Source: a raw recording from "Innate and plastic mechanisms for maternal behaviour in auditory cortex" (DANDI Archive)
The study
The authors image calcium in excitatory or inhibitory neurons of the auditory cortex of female mice while playing pure tones, recorded pup distress calls and altered calls. They ask how much of the cortex's sensitivity to pup calls is innate, and how experience with pups and oxytocin shape it.

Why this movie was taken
The collection compares sessions before co-housing, at first pup retrieval and 24 h later. This C57BL/6 virgin female was co-housed with a mother and litter and imaged in vivo 24 h after she first retrieved pups. Pitch-shifted versions of a pup call were played; the session name suggests call 71b (listed as prototypical) shifted by 3, 6 and 9 semitones, but this reading is unsure. Sound times are not stored. One grey panel shows two-photon imaging of a calcium indicator (name not recorded) in inhibitory neurons; a cell brightens as calcium rises with firing. 232 frames, about 0.26 s apart, 0 to 59.14 s, an excerpt from raw frames 445-678 of 980. Three-frame running mean (0.8 s), slight smoothing, fixed contrast; motion and bleaching uncorrected. Scale not recorded; the picture may be rotated or mirrored.

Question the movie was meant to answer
Do inhibitory neurons in the auditory cortex change their calcium signal while pitch-shifted pup calls are played, and if so, which cells and when?

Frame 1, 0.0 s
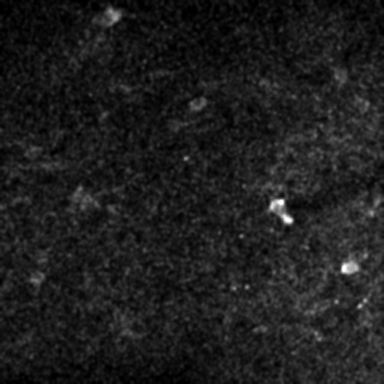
The inhibitory neurons of this auditory cortex are a sparse population embedded among unlabelled excitatory cells. In mouse cortex generally, GABA-releasing interneurons are a minority, roughly a fifth or less of neurons, and they set the gain, timing and frequency tuning of their excitatory neighbours. When such a cell fires, voltage-gated channels admit calcium, which binds the indicator. Brightness therefore rises quickly with spiking and decays over about a second as calcium is pumped out, blurring single spikes. The experiment asks whether shifting a pup call in pitch recruits these cells in a female that began retrieving pups a day earlier, when experience and oxytocin may have broadened or retuned her responses.

At this moment most labelled somata are dim, consistent with low calcium. One in the upper middle shows a faint rim around a darker centre, as expected when indicator is kept out of the nucleus. Two sites stand out: a soma with a small bright lobe against it, perhaps a proximal dendrite or second cell, and a compact soma nearer the edge. They may be firing, or may simply hold more indicator or have high resting calcium; one frame cannot decide. Fine bright puncta are probably neurites crossing the focal plane.

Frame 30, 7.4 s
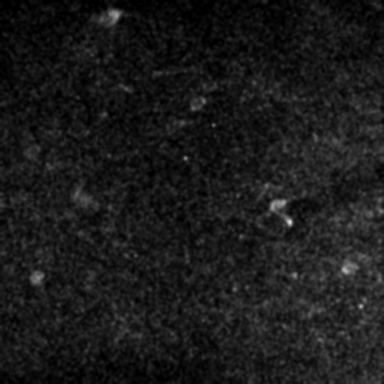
The two brightest inhibitory neurons hold nearly constant brightness for about six seconds. A brief burst would have faded in that time, so this favours high resting calcium, steady firing or abundant indicator. Between 6.1 and 7.4 s both dim together, the compact soma most strongly. Calcium extrusion after firing stops could be that fast, and shared inhibition could silence both cells.

However, the tissue has probably moved slightly in depth. A faint curved outline, perhaps a neurite, appears beside the lobed soma, its lobe now sits at the end of a thin stalk, and some puncta vanish while others appear. Calcium loss alone would dim structures without exchanging them. The stalk makes a proximal process likelier than a second cell.

The soma near the opposite edge looks rounder and somewhat brighter, which the same shift could explain. The upper-middle cell barely changes. No call-evoked response can be claimed yet; recovery of both dimmed cells with the original puncta would support movement.

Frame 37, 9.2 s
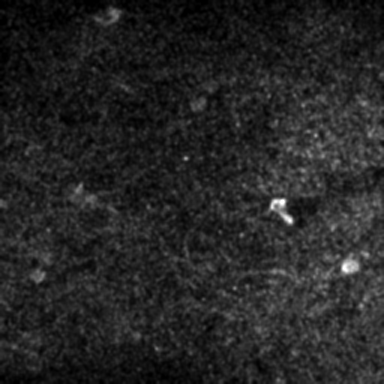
The two bright inhibitory neurons regain their signal together over about a second, but tissue returning toward its earlier depth explains this better than a call response. Both brighten steadily from 7.7 to 8.7 s. As they do, the lobed cell resolves into a bright rim around a darker centre, probably its nucleus, joined to a thicker process, while the faint curve beside it disappears and the original puncta sharpen again. The soma near the opposite edge fades, reversing its earlier rise. Renewed firing could raise calcium in both cells this fast, but would not by itself remove the curve.

From 9.0 to 9.2 s a different event begins. The neuropil brightens by more than half beyond the lobed cell, and a long curved fibre emerges between the two bright cells. The upper-middle cell keeps its own signal and only loses contrast against this brighter surround, and the isolated punctum stays. The movement at 7.4 s dimmed both bright cells without brightening neuropil at all, so calcium entering many fine axons and dendrites is the likelier cause here. The lobed cell dims slightly and the tissue moves a little, so a small focus change may be superimposed.

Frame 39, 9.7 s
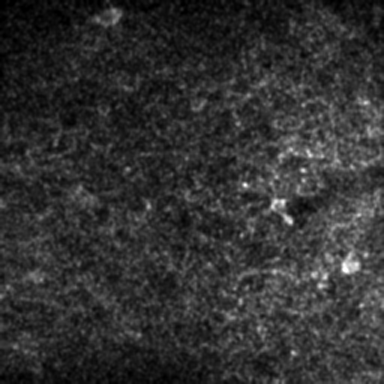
The mesh of fine inhibitory axons and dendrites roughly doubles in brightness beside the two bright cells and rises across the whole field, most probably because a shared burst sends calcium into axons and boutons. Bright puncta and beaded strands emerge beyond the lobed cell. The compact soma brightens with the mesh and gains a short process, probably a dendrite base. The upper-middle cell fades from view mainly because its surround brightens, since its own excess signal holds.

The tissue also shifts slightly. The lobed cell dims by about a sixth and its process thins, the isolated punctum loses about half its contrast, and another punctum appears. Movement can therefore change which fibres are seen, but it hardly accounts for a rise in diffuse signal over every part of the field, which the larger displacement at 7.4 s did not produce. The running average may stretch a sudden onset into this half-second ramp.

Faint rings of labelled processes now enclose darker, cell-sized areas. These may be inhibitory terminals around unlabelled excitatory somata, as basket cells form in other cortical work, or weakly labelled cells.

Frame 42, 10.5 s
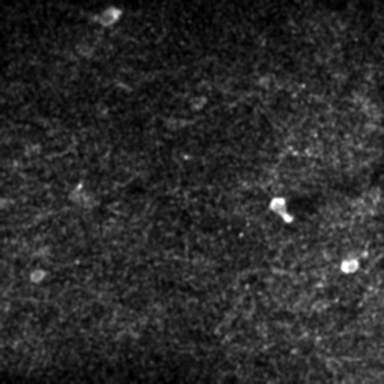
The inhibitory cell bodies brighten while the neuropil fades, most simply a somatic calcium rise that lags the burst in axons and dendrites. The lobed soma climbs well past its signal before the event, the compact soma keeps brightening, and the opposite-edge soma and multipolar neuron start to rise. A return to the earlier depth would restore earlier brightness, but would not overshoot it. In the striatum, neuropil of labelled cholinergic interneurons likewise leads their somata and decays faster (PMC6338468), although that tissue and cell type differ.

The mesh and most beaded strands dim chiefly after 10.2 s, as calcium clears from thin processes, and the faint rings around cell-sized dark areas disappear. The compact soma loses its short dendrite-like process. The isolated punctum recovers its full contrast, so the tissue does settle back slightly and some sharpening of the opposite-edge soma is refocusing. No sound time is known, so the burst cannot be called a response to a particular call.

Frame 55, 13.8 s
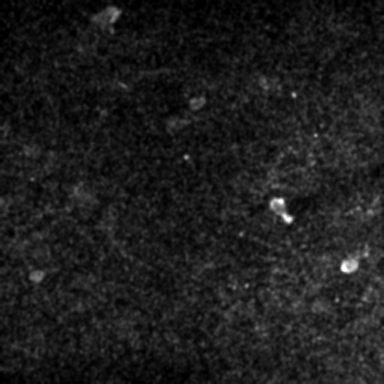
The inhibitory neuron near the opposite edge takes on a large calcium load, its signal about tripling by 11.0 s and staying high until about 13 s. The lobed and multipolar cells peak near 10.8 s, so the somata follow the neuropil burst of 9.7 s by about a second. Firing that outlasts the burst, or slow calcium build-up in large somata, would produce this order. The opposite-edge cell's ring fills in as it brightens.

Single neurites then light up and fade separately. A beaded branch beyond the lobed cell brightens by 11.5 s. By 12.8 s a curved fibre between the two bright cells and a forked fibre across the field appear along much of their length; both are nearly gone by 13.8 s. The compact soma brightens by about a half, peaks at 13.1 s with its darker centre filled in, then dims. Meanwhile the lobed cell, its process and the isolated punctum keep their form, so a large depth shift is unlikely. Spikes invading dendrites or axons could admit calcium along whole segments like this, though their parent somata cannot be traced.

The curved fibre is the one seen at 9.2 s, and its return with much less neuropil supports calcium entry then too.

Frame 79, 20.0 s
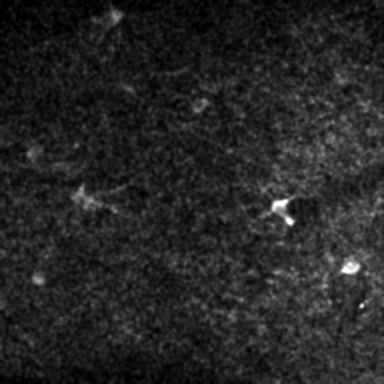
The upper-middle inhibitory neuron gives its clearest somatic calcium rise so far, and the opposite-edge cell rises with it. From 17.9 to 18.9 s the upper-middle cell's rim brightens nearly threefold, far above its earlier level. The isolated punctum and the lobed cell keep their form, so a focus change alone is unlikely. The edge soma also more than doubles, but it had dimmed during a small displacement near 17.6 s, so part of its gain is recovery. Near-simultaneous spiking, perhaps from common excitatory input, fits, but the call timing is unknown.

Earlier, a beaded neurite again arcs beyond the lobed cell at 14.8–15.9 s and is gone by 16.9 s. It outlasts a brief change of focus at 14.8 s, so calcium in an active axon or dendrite probably contributes.

By 20.0 s both somata have dimmed, but the tissue has moved again: cells are displaced together, the punctum is lost, and the lobed cell shows new fine processes. A hazy patch resolves into a multipolar neuron with branching dendrites, and the neuropil brightens on the lobed cell's side. The somatic dimming therefore cannot be read purely as calcium clearance, nor the neuropil gain as firing.

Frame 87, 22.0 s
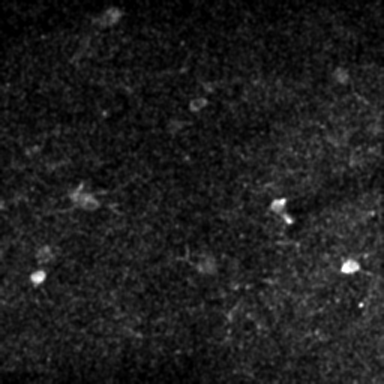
Several inhibitory neurons now probably carry a calcium rise, though it begins during another depth shift. Between 20.2 and 20.7 s the compact soma brightens until its darker centre fills in, the soma near the opposite edge brightens from a faint disc, and the multipolar neuron brightens too. Faint somata appear in the same step, such as a hazy one between the multipolar and compact cells. New tissue has entered focus, so the onset cannot be read as firing alone.

The later time courses are more informative. The edge soma nearly triples by 21.0 s while the displacement hardly changes. The multipolar neuron fades after 21.0 s. The lobed cell peaks around 21.0–21.2 s and dims with the compact soma by 22.0 s, while the edge soma stays bright. The punctum beyond the compact soma persists throughout, so calcium clearing at different rates after a shared burst is plausible, although the lobed cell's thinning process suggests some remaining drift.

The neuropil peaks near 20.2–20.5 s and fades as these somata brighten, the same order as at 9.7–11.0 s. A shared neurite burst followed by slower somatic calcium would explain both, about ten seconds apart. The upper-middle cell barely joins in.

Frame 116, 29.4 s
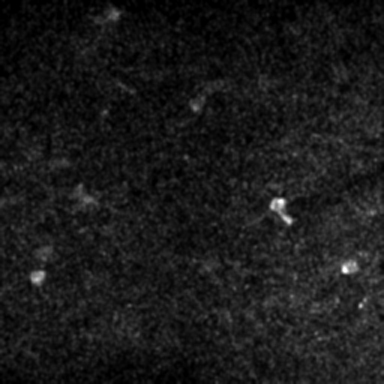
The inhibitory neurons rise again in a staggered sequence that starts in the neuropil and ends in the somata. By 23.3 s the earlier rise has faded from the lobed and compact cells and partly from the opposite-edge soma. The neuropil then brightens from 24.6 to 25.1 s, about five seconds after its last rise, and the compact soma refills with it. The lobed cell peaks around 25.6 s and the multipolar neuron near 25.9 s. The opposite-edge soma climbs more than two and a half times to its highest level so far by 26.4–26.6 s, then declines over several seconds. Input arriving together but driving each cell at its own pace could produce this order. The compact cell's rise is less secure, because the nearby punctum dims and recovers with it, as a focus change would also cause.

An elongated cell beside the multipolar neuron brightens roughly fourfold in under a second around 26.6 s and fades over about two seconds. That sharp rise and slower decay is what a brief burst with calcium clearance would give, although it could be passing through focus.

From 25.6 s the punctum beyond the compact soma gives way to a small group, so the tissue drifts too. By 29.4 s most somata are dimmer, the upper-middle cell loses its ring and the lobed cell gains a thin neurite, so clearance and movement probably overlap.

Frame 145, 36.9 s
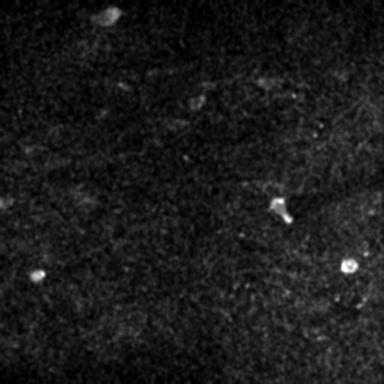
Separate inhibitory neurites, then the neuropil of one side, then several somata show calcium changes that movement explains poorly. Between 30.7 and 35.6 s the isolated punctum and a pair of puncta between the lobed and compact cells stay in view, so depth is fairly steady there. Beaded strands near the lobed cell and past the compact soma appear at 33.3 s and are gone by 34.3 s. Spikes invading axons with boutons would probably cause such brief, segment-wide signals.

At 34.6–35.3 s the neuropil on the side away from the lobed cell brightens by nearly half, while that around the lobed cell changes little, so the drive is local rather than field-wide. Weaker and stronger neuropil rises have now come near 10, 20, 25, 30 and 35 s, multiples of about 5.1 s. A regular outside drive, probably the sound schedule, would give such spacing, but an intrinsic rhythm or regular movement is possible.

The opposite-edge soma, low since about 33.8 s, triples between 35.1 and 36.4 s, following this neuropil rise by about a second. The far-corner cell and its process brighten by 35.8 s and the compact soma by 36 s, while the multipolar neuron stays dim. By 36.9 s the compact soma shows a clear ring, so some refocusing may contribute.

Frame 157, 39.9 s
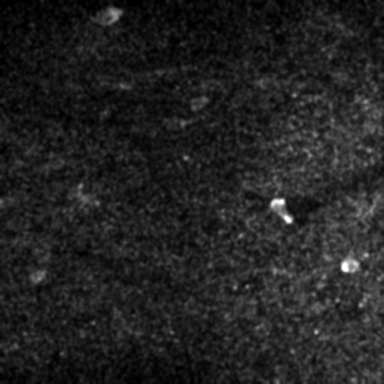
The inhibitory neuron near the opposite edge loses its calcium signal while the lobed cell holds steady, so the two are not following a common drive. The edge soma dims most steeply just after 36.9 s, then more slowly to a faint disc by about 39.4 s. That course fits calcium being pumped out after firing stops, and the isolated punctum persisting throughout argues against a large depth shift. Still, its neighbour, the multipolar neuron, regains branches by 39.9 s, so local tilt could contribute. A small elongated profile beside the upper-middle cell brightens to about 38.4 s and then fades, perhaps another brief response.

Between 39.4 and 39.9 s, neuropil brightens around the lobed cell and beyond it, and a branched fibre appears beyond the compact soma. Calcium entering many neurites is plausible because the lobed cell keeps its form, but earlier gains like this were partly focal. The brighter mesh outlines a dark, indicator-free band beside the lobed cell, probably a blood vessel or its shadow.

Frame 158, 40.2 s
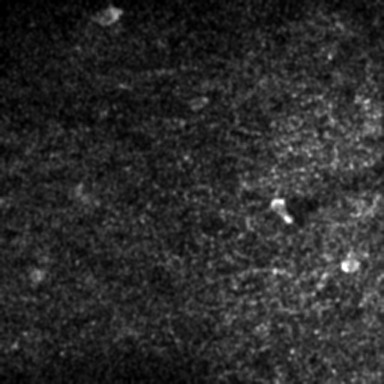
The inhibitory neuropil brightens steeply around the lobed and compact cells, probably as a shared burst fills many axons and dendrites with calcium. The same fibres seen at 9.7 s are recruited again. A beaded, curved fibre emerges between the two bright cells, the compact soma gains a short process, probably a dendrite base, and faint rings outline dark, cell-sized spaces. Recurrence of the same set could also mean the tissue has slid to the same depth. However, the field is hardly displaced, the isolated punctum stays in place and the lobed cell keeps its form.

The upper-middle cell's ring and the multipolar neuron's branches look weaker mostly because the mesh around them brightens. One of the pair of puncta near the fibre softens while the other persists, so a slight focus change may be mixed in.

The rise comes about 30.5 s after the one at 9.7–10.0 s and about five seconds after that near 35 s, so it falls on the same roughly 5.1 s beat. A regular sound schedule would explain that, but no sound time confirms it.

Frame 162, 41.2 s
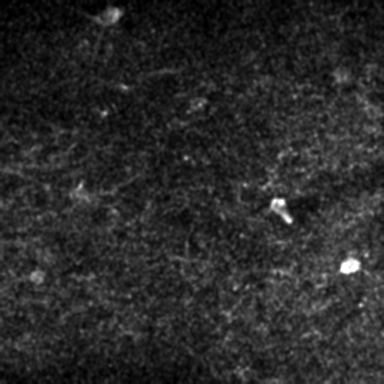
The inhibitory neuropil reaches its brightest at 40.5 s, more than double its resting level beside the lobed cell, and the compact neuron's calcium then climbs as the mesh fades. The compact soma holds its signal at 40.5 s, losing only contrast against the bright mesh, then rises to about half again its resting level by 41.2 s, its darker centre almost filled. The multipolar neuron starts to brighten in the same second. Neurites leading and somata lagging by under a second to a second repeats the order at 9.7–11.0 s, which fits fast filling of thin processes and slower accumulation in larger somata.

The isolated punctum stays crisp through the peak and afterwards, and the tissue hardly shifts, so depth change is a minor contributor. It is not absent. A punctum beyond the compact soma sharpens slightly, a hazy soma emerges beyond the lobed cell, and the lobed cell's process thins and thickens again.

The curved fibre is strongest at 40.5–40.7 s and has largely faded by 41.2 s, as calcium would clear from a thin axon or dendrite. A startle or whisk could accompany such a burst: sounds evoke small body movements in other mouse work (PMC9905016).

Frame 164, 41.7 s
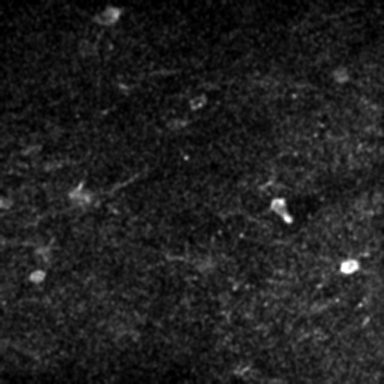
The somatic phase of the calcium rise spreads to more inhibitory neurons as the neuropil clears. From 41.2 to 41.7 s the opposite-edge soma gains about two fifths and the multipolar neuron about a third. A faint branched cell beside the edge soma and a hazy soma between the multipolar and compact cells brighten with them. The isolated punctum keeps its contrast, so cells that fired in the burst, with dim somata becoming visible only as their calcium rises, are a better explanation than a new depth. The upper-middle cell sharpens into a ring with little change in its own signal, mostly because its surround darkens.

A similar set of cells emerged at 20.7 s, also just after a neuropil rise. The same cells probably follow the same drive, although that earlier onset was mixed with movement.

The compact soma stays near its peak and only begins to dim, its darker centre just reopening by 41.7 s. Calcium clearance would do this, as would a small shift through its nucleus. The lobed cell keeps its shape and dims slightly, so it does not share the somatic rise this time.

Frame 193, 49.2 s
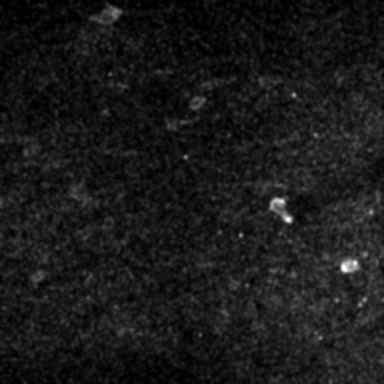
One inhibitory neuron gives the cleanest single-cell calcium event of the recording so far. The dim, tapered cell beside the upper-middle neuron brightens about threefold between 43.0 and 43.8 s, including the process at its tip, and is nearly back to its resting level by 44.5 s. Its ring-shaped neighbour and the isolated punctum hardly change, so a brief burst of spikes explains this better than movement.

The compact soma first loses its earlier gain smoothly, from 41.7 to about 42.5 s, while those landmarks hold. That is the decay expected after firing and supports a calcium rise in this cell at 41.2 s. The opposite-edge soma stays raised until about 43.5 s, then fades to a faint patch by 45.6 s and partly returns near 46.6 s. Its hazy branched neighbour rounds up at 44.3 s and the tissue is displaced near 45 s, so this later part is less secure.

The beaded neurite beyond the lobed cell lights up again at 45.1–46.4 s, and a short beaded segment between the lobed and compact cells at 47.9 s. Both are gone by 49.2 s while the isolated punctum and the lobed cell's process persist, so calcium in axons or dendrites is plausible. The population otherwise quiets.

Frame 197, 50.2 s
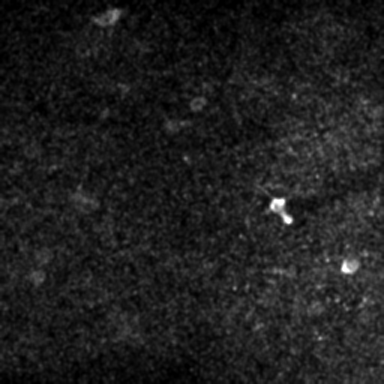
The lobed inhibitory neuron probably gains calcium, but tissue movement accompanies the rise. Its soma and stalk-like process brighten steadily from 49.4 to 50.2 s, and by 49.9 s a thin neurite is visible leaving the soma on the side opposite the process. Spikes invading the dendrites could raise calcium in all three parts together. The compact soma does not follow: one side fades and it is left as a bright crescent, so any drive is not shared by these two cells.

The tissue is displaced slightly near 49.9 s. The isolated punctum softens, the punctum closest to the lobed cell loses about half its contrast, and a hazy patch appears next to the opposite-edge soma. The pair of puncta between the two bright cells stays visible, so the shift is small or uneven.

Neuropil around the lobed cell begins to brighten by 50.2 s, about ten seconds after its last large rise. Here the lobed cell brightens before the neuropil does, whereas at 9.7 s it dimmed as the neuropil rose. Its recovery makes bleaching an unlikely cause of the weakening I noted at 49.2 s.

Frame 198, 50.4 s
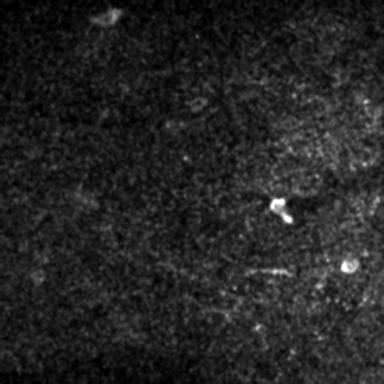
A neurite lying between the lobed and compact inhibitory neurons takes on calcium at the start of another neuropil rise. A faint streak at 50.2 s becomes a long, beaded segment within a quarter-second. Spikes invading an axon could load a whole stretch with its boutons this fast. The sharpening isolated punctum and nearly unchanged lobed cell argue against a large shift.

The neuropil beyond the lobed cell gains about a third in the same step, turns granular and outlines dark, cell-sized spaces, and a second thin fibre emerges farther off. This is the set of fibres that lit up at 9.7 and 40.2 s, so the same inhibitory processes are probably being recruited again. The upper-middle cell's ring and the multipolar neuron lose contrast as their surround brightens. A slight return in depth after the displacement at 49.9 s may add to the change.

The compact soma's centre darkens within a clearer rim, giving no sign that it fires with the fibre.

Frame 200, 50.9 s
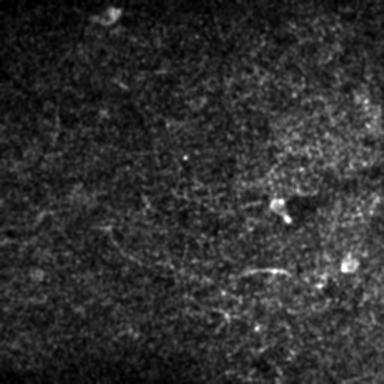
The shared burst in inhibitory axons and dendrites peaks, with neuropil beside the lobed cell more than double its level at 49.7 s and a rise across the whole field. The curved fibre between the lobed and compact cells lengthens, a long, thin neurite emerges across the middle of the field from 50.7 s, and the compact soma shows a short process, probably a dendrite base. The isolated punctum brightens to its highest contrast of the recording so far and the tissue is barely displaced, so calcium entry is likelier than a slide to another depth.

The fibre has accompanied a large neuropil rise three times, near 10, 40.5 and 50.9 s, and lit up at 13 s with much less neuropil. It is therefore probably an axon or dendrite that fires with the population and sometimes without it. The three large rises sit on multiples of the same beat of about 5.1 s, as a regular sound sequence would produce, though not every beat brings a large rise.

The lobed cell dims slightly while its process thins, so some focus change or a fading of its earlier rise is mixed in. The upper-middle ring dissolves mainly into the bright surround.

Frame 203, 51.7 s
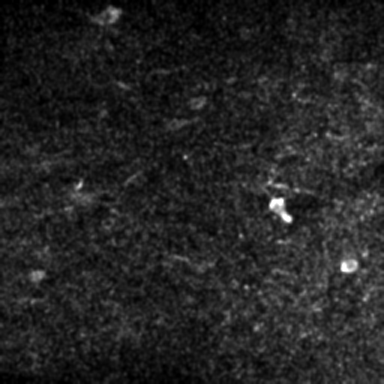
The inhibitory somata gain calcium as the neuropil clears over about 0.8 s, the same order that followed the rises at 9.7 and 40.5 s. The curved fibre between the lobed and compact cells fades step by step, along with the long mid-field neurite and the mesh. Meanwhile the multipolar neuron's signal doubles and it gains a bright short process, and the opposite-edge soma brightens by about two thirds. Thin processes would fill and clear faster than somata, so one burst could produce both trends. The isolated punctum stays crisp, which limits how much of this is a depth change, although some puncta fade and return.

The lobed cell's soma and process brighten steadily, and a beaded neurite emerges just beside it, bordering the probable vessel. Spikes loading an axon and this soma are plausible, with slight refocusing not excluded. The compact soma loses its short process and opens into a clear ring without filling as it did at 41.2 s. It does not fire with the others this time, so the recruited set varies from burst to burst.

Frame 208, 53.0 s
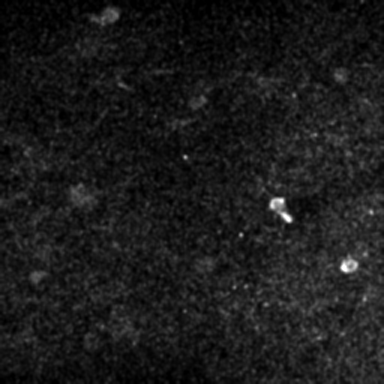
The calcium rise in the inhibitory somata subsides over about a second. The multipolar neuron peaks near 52.2 s, when its branches are longest on both sides, then loses nearly two fifths of its signal and becomes a hazy patch by 53.0 s. The opposite-edge soma falls by nearly half, and the lobed soma dims by about a fifth as its centre darkens. Falling together after a shared rise fits calcium being pumped out once firing stops, while the neuropil returns to its resting level.

The tissue probably also drifts a little. Small puncta between the lobed and compact cells sharpen as the branches go, and a round, hazy soma emerges beyond the lobed cell; clearance would not bring in new structures. The loss of the multipolar cell's finest branches may therefore be partly focal.

The beaded neurite beside the lobed cell holds until about 52.2 s, thins by 52.5 s and is nearly gone by 53.0 s, outlasting the mesh by about a second. The compact soma shows a clear ring, with no sign of a new calcium rise.

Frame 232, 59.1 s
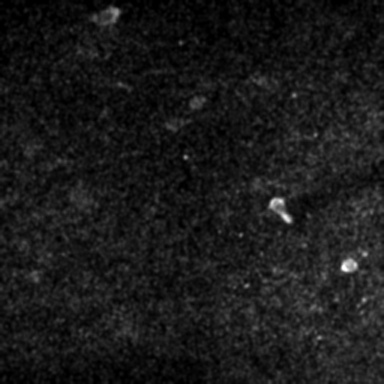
The inhibitory population is quiet and out of step at the end, with two cells showing possible calcium changes. The opposite-edge soma fades by 55.0 s, brightens at 56.1–57.1 s, then sinks to a faint patch by 59.1 s. Brief firing followed by calcium clearance would fit, especially as the lobed cell keeps its form, and this rise comes about five seconds after the cell's last one. However, hazy somata near the multipolar and lobed cells weaken and partly return, so small depth changes probably contribute.

The compact soma goes from a ring at 54.0 s to a nearly filled disc by 56.1 s and stays mostly filled. Added calcium is possible, but a punctum beside it varies too, and a plane leaving the nucleus would also fill the centre. The lobed cell's modest late dimming is no clear decay.

No neuropil burst accompanies this beat. Across the recording, neuropil, single neurites and several somata probably changed calcium, the neuropil on a beat of about 5.1 s. That beat suggests a regular sound schedule, but without sound times no change can be assigned to a particular pitch-shifted call.

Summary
These inhibitory neurons are sparse cells that, in cortex generally, control the gain, timing and tuning of excitatory neighbours. Spikes admit calcium quickly and clearance takes about a second or more. The lobed and compact cells stay bright throughout, while most others remain dim.

The main event is a recurring burst in the mesh of axons and dendrites. Near 9.7, 40.5 and 50.9 s the neuropil beside the lobed cell more than doubles and the whole field rises, with smaller or more local rises near 20, 25, 30 and 35 s. Somata such as the opposite-edge, multipolar and, in some bursts, compact or lobed cells peak about a second later. The same curved fibre lights up in the three large bursts. The tissue also shifts slightly, clearly at 7.4 and 20 s. Yet the displacement at 7.4 s brought no neuropil gain, and landmarks largely held at 40.5 and 50.9 s, so calcium is the likelier cause of those bursts.

Other activity is more local. Neurites light up separately at 11–13, 33.3, 45–46 and 47.9 s. The upper-middle soma nearly triples at 18.4–18.9 s, an elongated cell flashes at 26.6 s, and a tapered cell triples at 43.3–43.8 s. The population ends mostly quiet.

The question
Probably yes, inhibitory neurons change their calcium signal, but no change can be tied to a particular pitch shift. The neuropil rises fall on a beat of about 5.1 s in every part of the field. A similar beat appears in this mouse's pure-tone session and in another mouse's pitch-shifted session, though not in two further recordings checked. A regular sound schedule is the likely cause, but sound times are not stored, and sounds also evoke small movements and arousal in other mouse work (PMC9905016, PMC13326863), which could drive the same activity.

The cells most consistent with this beat are the opposite-edge soma (rises near 11, 21, 26.5, 36.4, 51.7 and 57 s) and, less securely, the multipolar neuron. The tapered cell at 43.5 s and the upper-middle cell at 18.9 s give clear single events off the beat. The compact cell rises at 13.1 and 41.2 s; its changes at 24.6 and 56.1 s are less secure. Sound times, motion correction and repeated trials would be needed to show pitch preference. One animal and session cannot show an effect of experience.

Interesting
1. Neuropil leads and somata follow by about a second. Thin processes may fill and clear faster, or axons from neurons outside the plane may fire first. Neuropil of labelled striatal interneurons also precedes their somata (PMC6338468). I am fairly confident of the order, not of its cause. Fast volumetric imaging with an axon-targeted and a soma-targeted indicator would separate these.

2. Large bursts occur on only some beats. If each beat is a sound, some pitch shifts may drive the inhibitory network strongly and others weakly, or response size may follow arousal. This is a guess. Aligning the bursts to the stimulus list, with pupil and face video, would test it.

3. The lobed and compact cells stay bright for 59 s. They could fire tonically, have high resting calcium or simply hold more indicator. The brightness is certain; its cause is unknown. Cell-attached recording, or local spike block beside a calcium-independent label, would separate these.

